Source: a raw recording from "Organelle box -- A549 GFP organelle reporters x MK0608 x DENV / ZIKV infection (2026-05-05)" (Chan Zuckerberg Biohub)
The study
Live human lung adenocarcinoma cells (A549), each well with one GFP organelle marker and one mCherry virus reporter, are imaged every 6 h with or without dengue or Zika virus, in MK-0608 (an inhibitor of viral genome replication) or its solvent DMSO.

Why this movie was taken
It is one of 16 fields of well E3, uninfected with 30 µM MK-0608, a drug-only control for uninfected DMSO (E2) and Zika-infected DMSO (E4). Fields of one well may overlap and are not independent replicates. Top left: GFP-SEC61B (endoplasmic reticulum). Top right: label-free phase, one plane. Bottom left: mCherry pAL17, a Zika translocation sensor; from general knowledge, such sensors sit in the endoplasmic reticulum until cut by viral protease, then enter the nucleus. Bottom right: merge, GFP green, mCherry magenta. Four frames, 0, 6, 12 and 18 h after the first; 0.353 µm per pixel. GFP is a maximum projection that may not span the cells' depth; the mCherry projection is not stated. Gamma is 0.7, contrast is fixed and bright parts can saturate; bleaching, drift and focus are uncorrected. Cells can move, divide or detach unseen between frames.

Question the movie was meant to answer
Without virus but with the drug, how do the endoplasmic reticulum, sensor distribution and cells look over 18 h, and does anything change?

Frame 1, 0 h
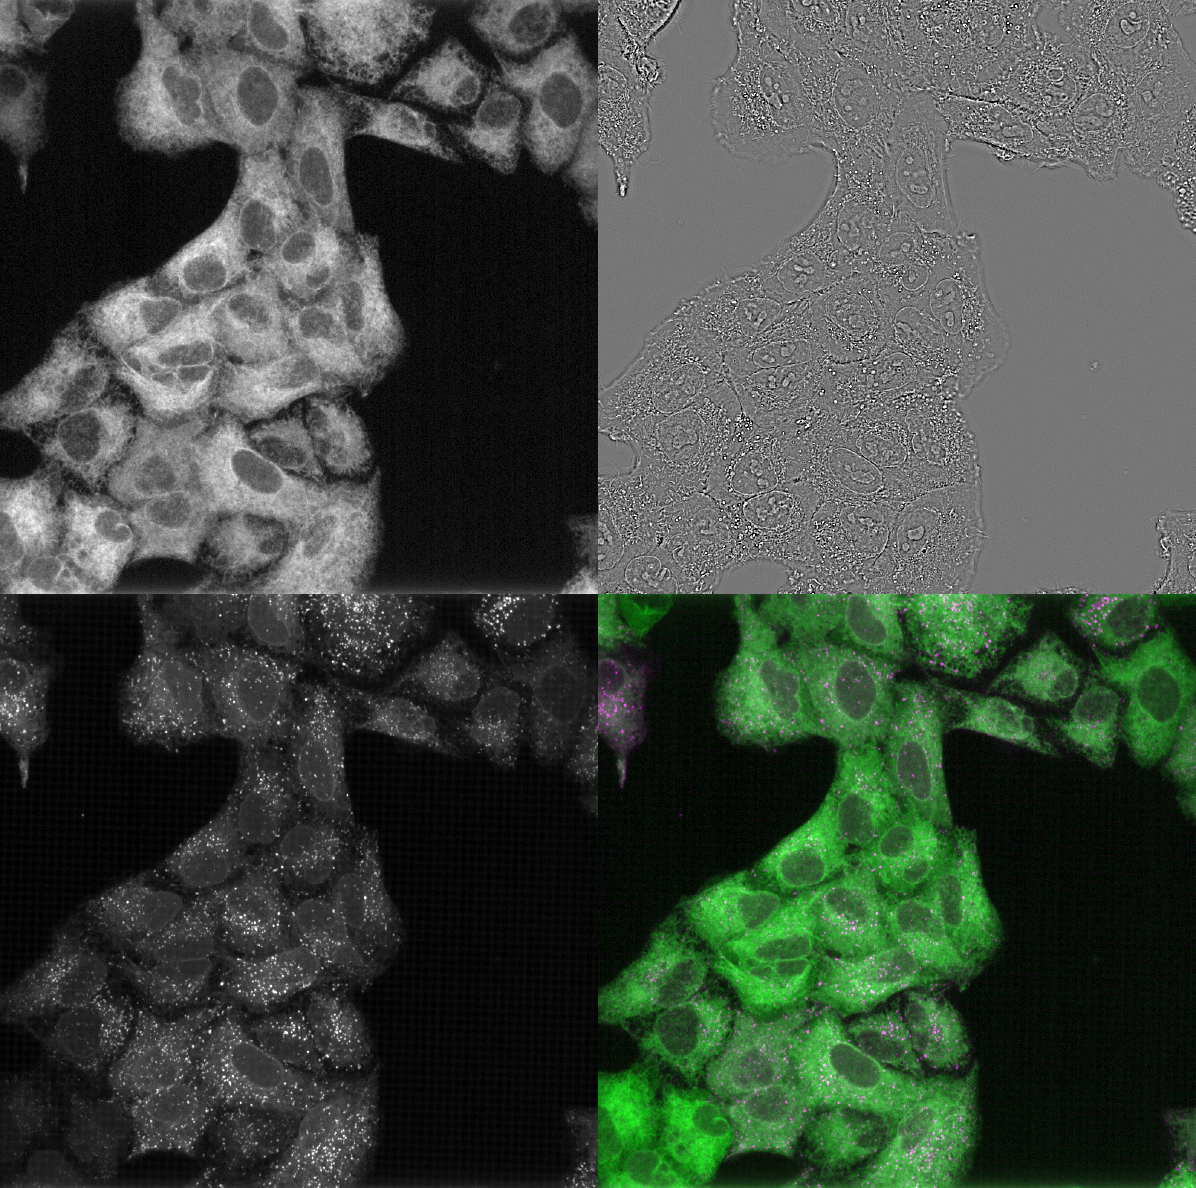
These A549 cells form a flat, spreading epithelial sheet with open ground on both sides. Their endoplasmic reticulum (ER) carries GFP-SEC61B, a subunit of the channel that passes new proteins into the ER. Because the nuclear envelope is continuous with the ER, the marker outlines dark nuclei as well as filling the cytoplasm, densely around nuclei and as a looser mesh in thin margins. Flaviviruses remodel this membrane into replication sites. MK-0608, a nucleoside analogue, blocks viral RNA synthesis; with no virus here, the wells test what the drug, culture and imaging do by themselves.

At this first time point the cells look healthy: they are spread and attached, with nucleoli visible in phase and broad lamellae at free edges. Several nuclei are indented or lobed, and SEC61B levels differ between neighbours, probably from uneven expression.

The mCherry sensor is not a plain ER pattern. It shows a faint haze, some nuclear rims and many bright cytoplasmic puncta, in amounts that vary by cell. The puncta are possibly lysosomes, where mCherry resists degradation, or aggregates. Many nuclei already carry a dim signal, roughly level with their cytoplasm. Without viral protease, that is the baseline against which later nuclear signal must be judged.

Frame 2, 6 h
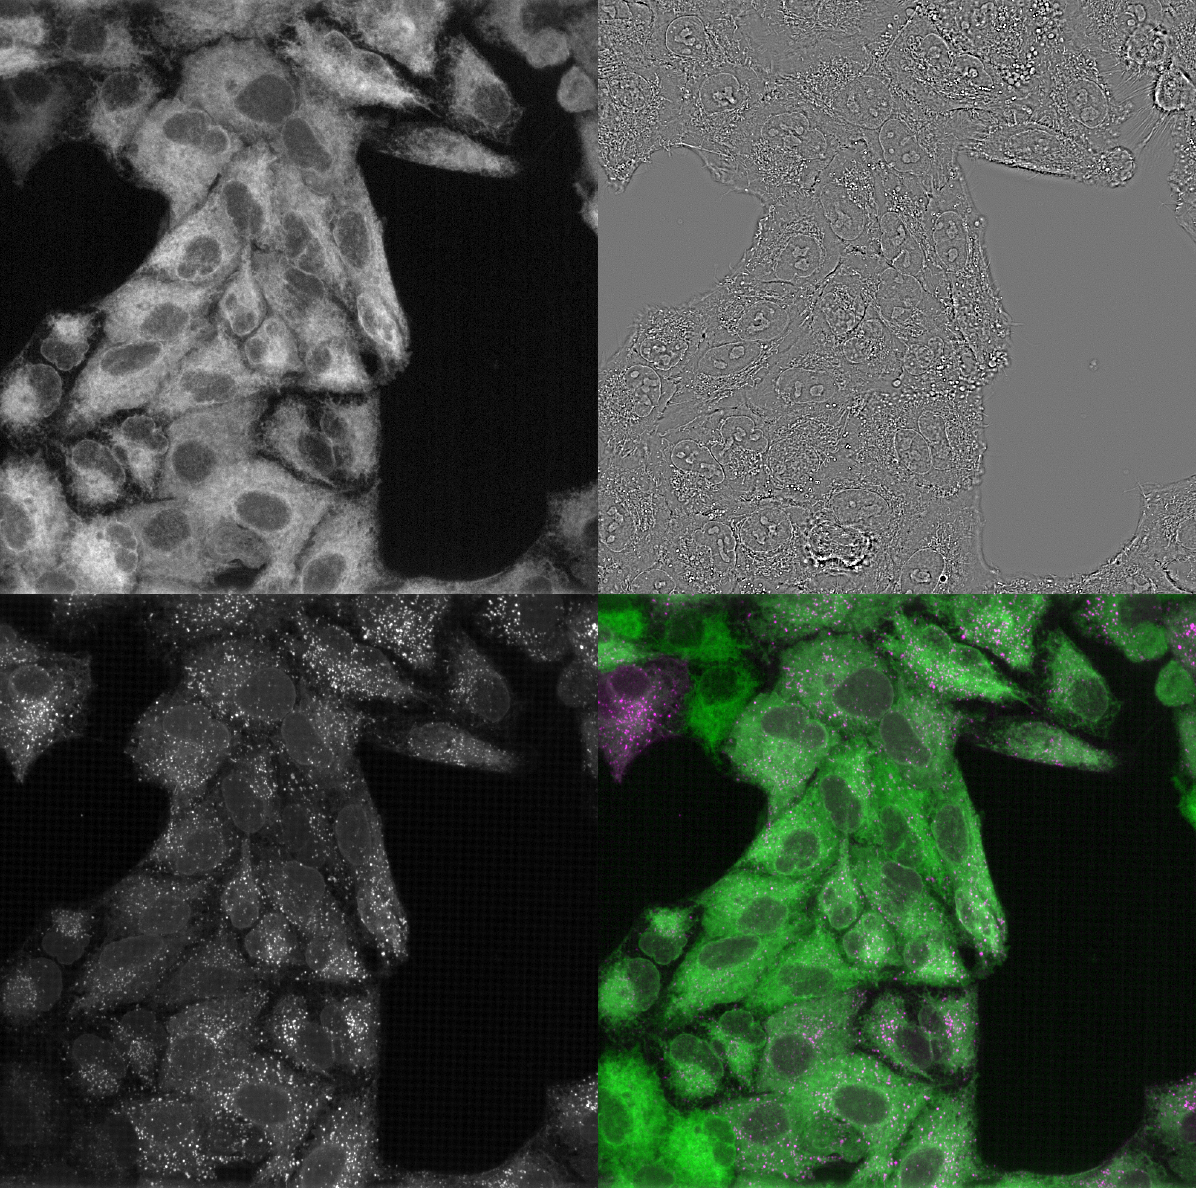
The sheet is actively rearranging and spreading while its ER stays intact, so that cell cover rises from about 62 to 70% of the field. Cells slide past and squeeze between neighbours, the narrow bridge has broadened, and two small gaps on the left and lower side have shrunk to remnants. A thin cell margin already spans the lower end of the large gap. This is ordinary motility of a subconfluent epithelium. A spindle-shaped cell at the upper edge now reaches further into open ground, and a teardrop-shaped one is drawn out within the crowded centre. SEC61B still marks nuclear rims and a continuous cytoplasmic network, with no collapse or new large inclusions; its level is about 10% lower, possibly from bleaching.

Two compact, rounded cells at the upper right, with fibres stretched to the substrate, are possibly daughters after division. A rounded, rough-edged cell in the lower sheet could be mitotic or dying; one phase plane cannot settle it. At the sheet edge facing the large gap, a compact, sensor-rich cell has a bright, folded nuclear rim and a granular margin, perhaps partly detaching or under local stress.

The sensor remains mainly punctate, with faint rims and dim nuclei and no general nuclear accumulation, as expected without viral protease. The sensor-rich, SEC61B-poor cell at the left edge has spread, showing a finer cytoplasmic mesh.

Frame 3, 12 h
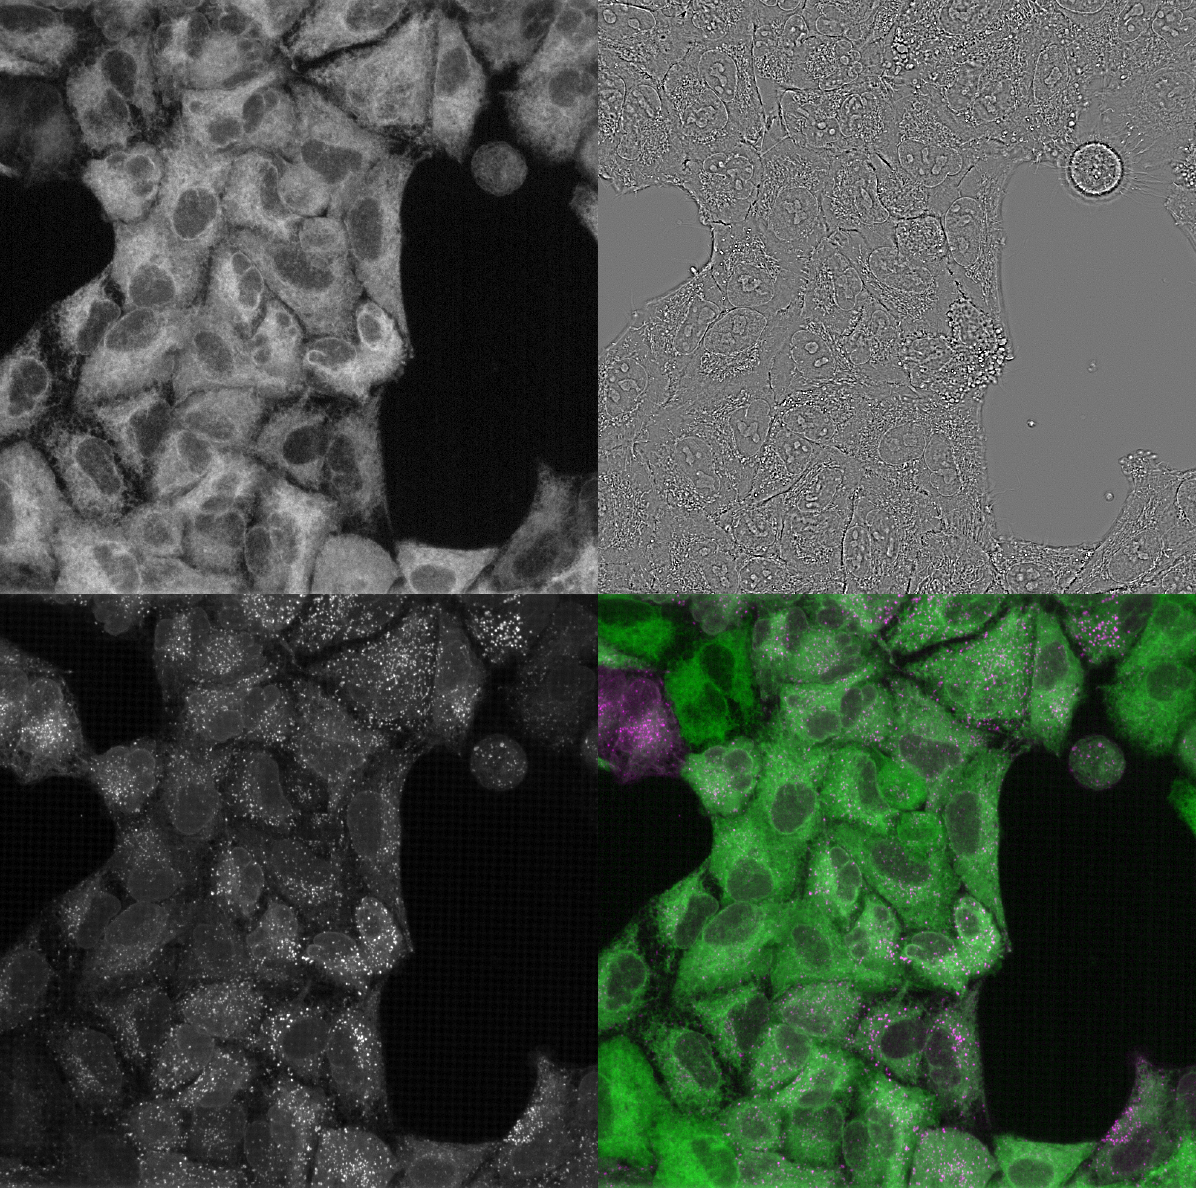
The sheet keeps spreading and packing under drug, and now covers about 77% of the field. Cells have advanced into the left gap, widening the bridge, and the cell margin at the lower end of the large gap has moved about 11 µm further into it. The spindle-shaped cell is no longer distinct, and flat cells lie where the two rounded ones stood at the upper right.

One cell in the upper gap has rounded into a smooth sphere about 19 µm across, anchored by fine retraction fibres. SEC61B fills it without a dark nucleus, which suggests mitosis after nuclear envelope breakdown, though no chromosomes are visible to confirm it. Two small, SEC61B-filled cells lie side by side in the central sheet. Both carry unusually little diffuse sensor, as did one nucleus there at 6 h, so they are possibly its daughters; cells lying over neighbours remain possible. Where the rough-edged cell had rounded, a flat cell with similarly sparse sensor now lies, so that cell may have flattened again rather than died.

At the edge facing the large gap, where one such cell stood at 6 h, two compact cells have bright, folded nuclear rims and a granular, possibly blebbing border, perhaps local stress. Elsewhere the ER stays reticular, with SEC61B only slightly dimmer than at 6 h. The sensor remains punctate, with nuclei near baseline, giving no sign of cleavage.

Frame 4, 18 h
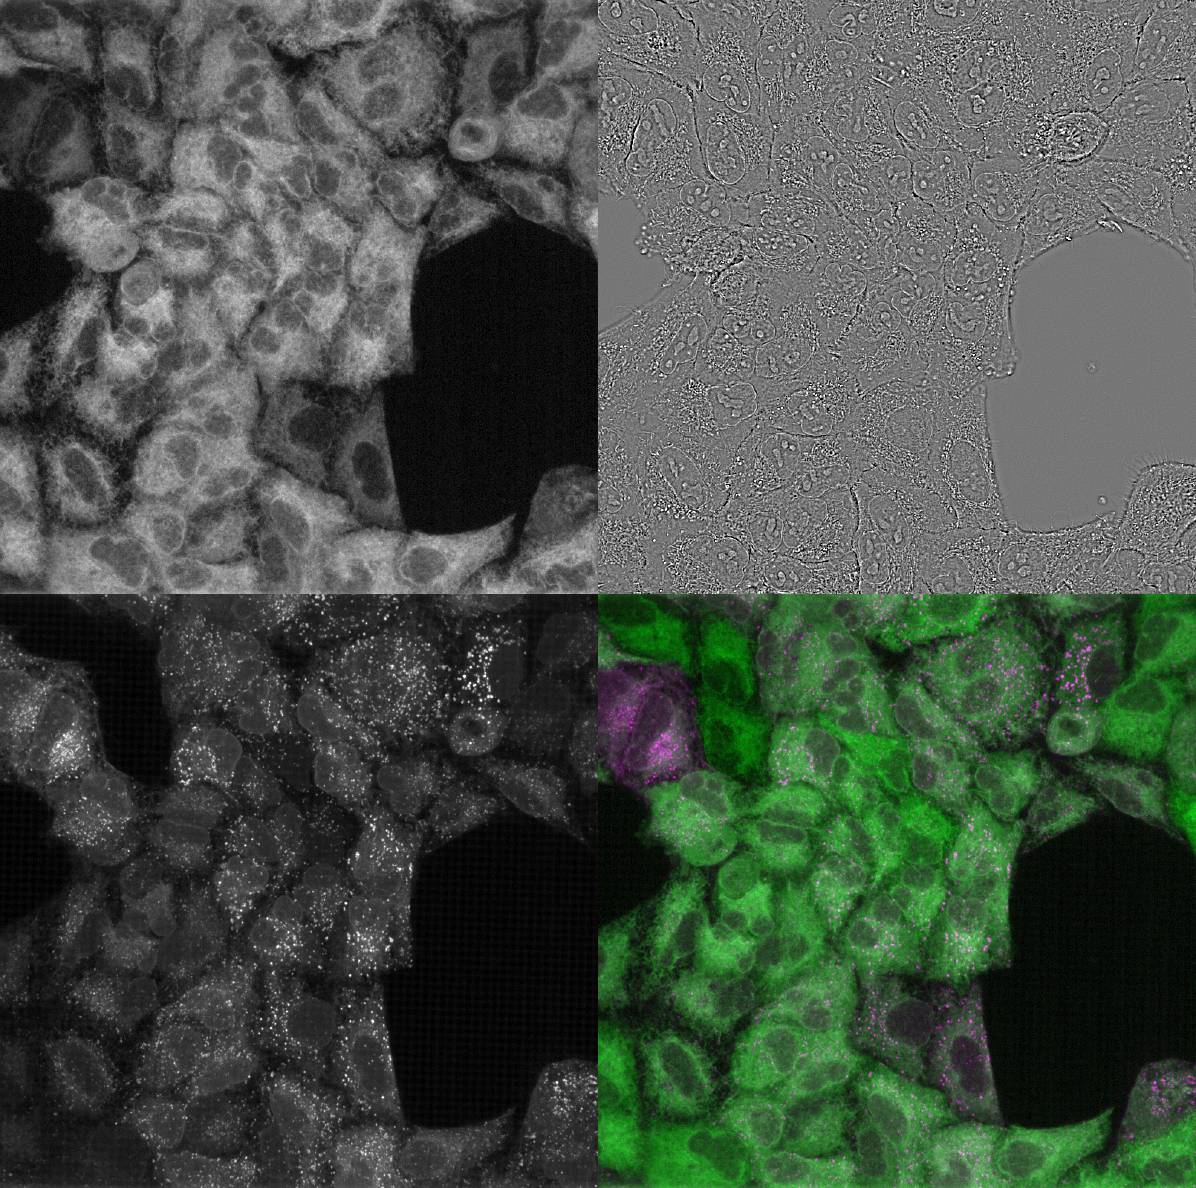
The sheet is still motile and probably still dividing after at least 18 h in the drug, and covers about 84% of the field. Cells have advanced over the upper part of the large gap and have halved the left gap, while a cell at the lower right has drawn back into a rounded edge with fine retraction fibres. Where the 12 h sphere sat, two small, flat cells with re-formed nuclear rims now border the gap. They could be its daughters, which would fit mitosis, but a rounded cell just above, with SEC61B ringing a dark centre, could instead be the same sphere; all carry similar sensor levels, so these do not decide it. The two sensor-poor cells of the central sheet are now spread, which fits daughters after division. Beside the left gap, two new round, SEC61B-filled bodies lie together, either dividing cells or cells overlying neighbours.

The compact, granular form at the edge of the large gap is gone. Two sensor-rich cells with reticular ER are now spread along the same stretch, with a brighter upper and a dimmer lower cell as before. They are probably the same two cells flattened, so any stress there was local and reversible, although replacement between frames cannot be excluded. Central cells are more crowded, with many lobed nuclei, a feature already present at 0 h.

SEC61B shows no collapse, and the sensor remains punctate, with nuclei near baseline. Attributing anything to MK-0608 requires comparison with E2.

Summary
A549 cells form a motile epithelial sheet that spreads into open ground while keeping its ER intact. SEC61B marks the ER and the nuclear envelope continuous with it, so a collapse of this network would be visible. At 0 h the cells are flat and attached, with reticular ER, nuclear rims and dim nuclei. Cell cover then rises from about 62% of the field to 70, 77 and 84%. By 6 h cells have broadened a narrow bridge, nearly filled small gaps and spanned the lower end of the large gap. At 12 h one cell has rounded into a sphere on retraction fibres, probably in mitosis, and two sensor-poor central cells may be new daughters. By 18 h small flat cells border the gap near the sphere's site, possibly its daughters, and the centre is more crowded. Compact, granular cells at the edge of the large gap, one at 6 h and two at 12 h, have probably flattened by 18 h, so any stress was local and reversible. The sensor remains mainly punctate throughout, in amounts that differ between cells, with nuclei near their starting level.

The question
The movie answers the descriptive question fairly clearly, but the effect of the drug only partly. All four frames show a reticular ER with nuclear rims and a punctate sensor without general nuclear accumulation, as expected without protease. In one Zika-infected field (E4), by contrast, many nuclei fill with sensor by 18 h and SEC61B gathers into dense bodies beside nuclei, so the sensor can respond. What changes here is the sheet: cells migrate, crowd and occasionally round up. SEC61B dims gradually, by about 17% over 18 h and mostly before 6 h. Two uninfected DMSO fields (E2) dim by about 12% and gain cover by a similar factor (1.35 and 1.41, against 1.36 here), so neither change need be a drug effect. No widespread toxicity is visible, but deaths or detachments between frames could be missed, and subtle ER changes are hard to judge in a projection. One well per condition cannot exclude a modest effect of MK-0608 on growth, motility or nuclear shape.

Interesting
1. Many nuclei are indented or lobed, apparently more at 18 h in the crowded centre. Lobed and fragmented nuclei are also plain in the E2 fields, so the drug is not needed for them; crowding or abnormal division could cause them. Lobing at 0 h is certain; the increase is an impression. Counting lobed nuclei against local density in E2 and E3, with DNA and lamin staining, would test whether the drug adds to it.

2. Sensor puncta persist and differ in size, with unusually large ones in an upper-right cell at 12 and 18 h. Puncta also fill E2 cells, so they are a feature of the reporter line rather than of the drug. They could be lysosomes, in which mCherry stays fluorescent [PMC3931630], or aggregates. LysoTracker or LAMP1 staining, and a lysosomal inhibitor, would test this.

3. The sheet's edge along the large gap becomes straight or concave in places from 6 h, where broad lamellae stood at 0 h; the bridge was concave from the start. In other epithelia such edges can carry tensile actomyosin cables. That is a guess here, since actin is unlabelled; actin and myosin imaging, or laser cutting of the edge, would test it.

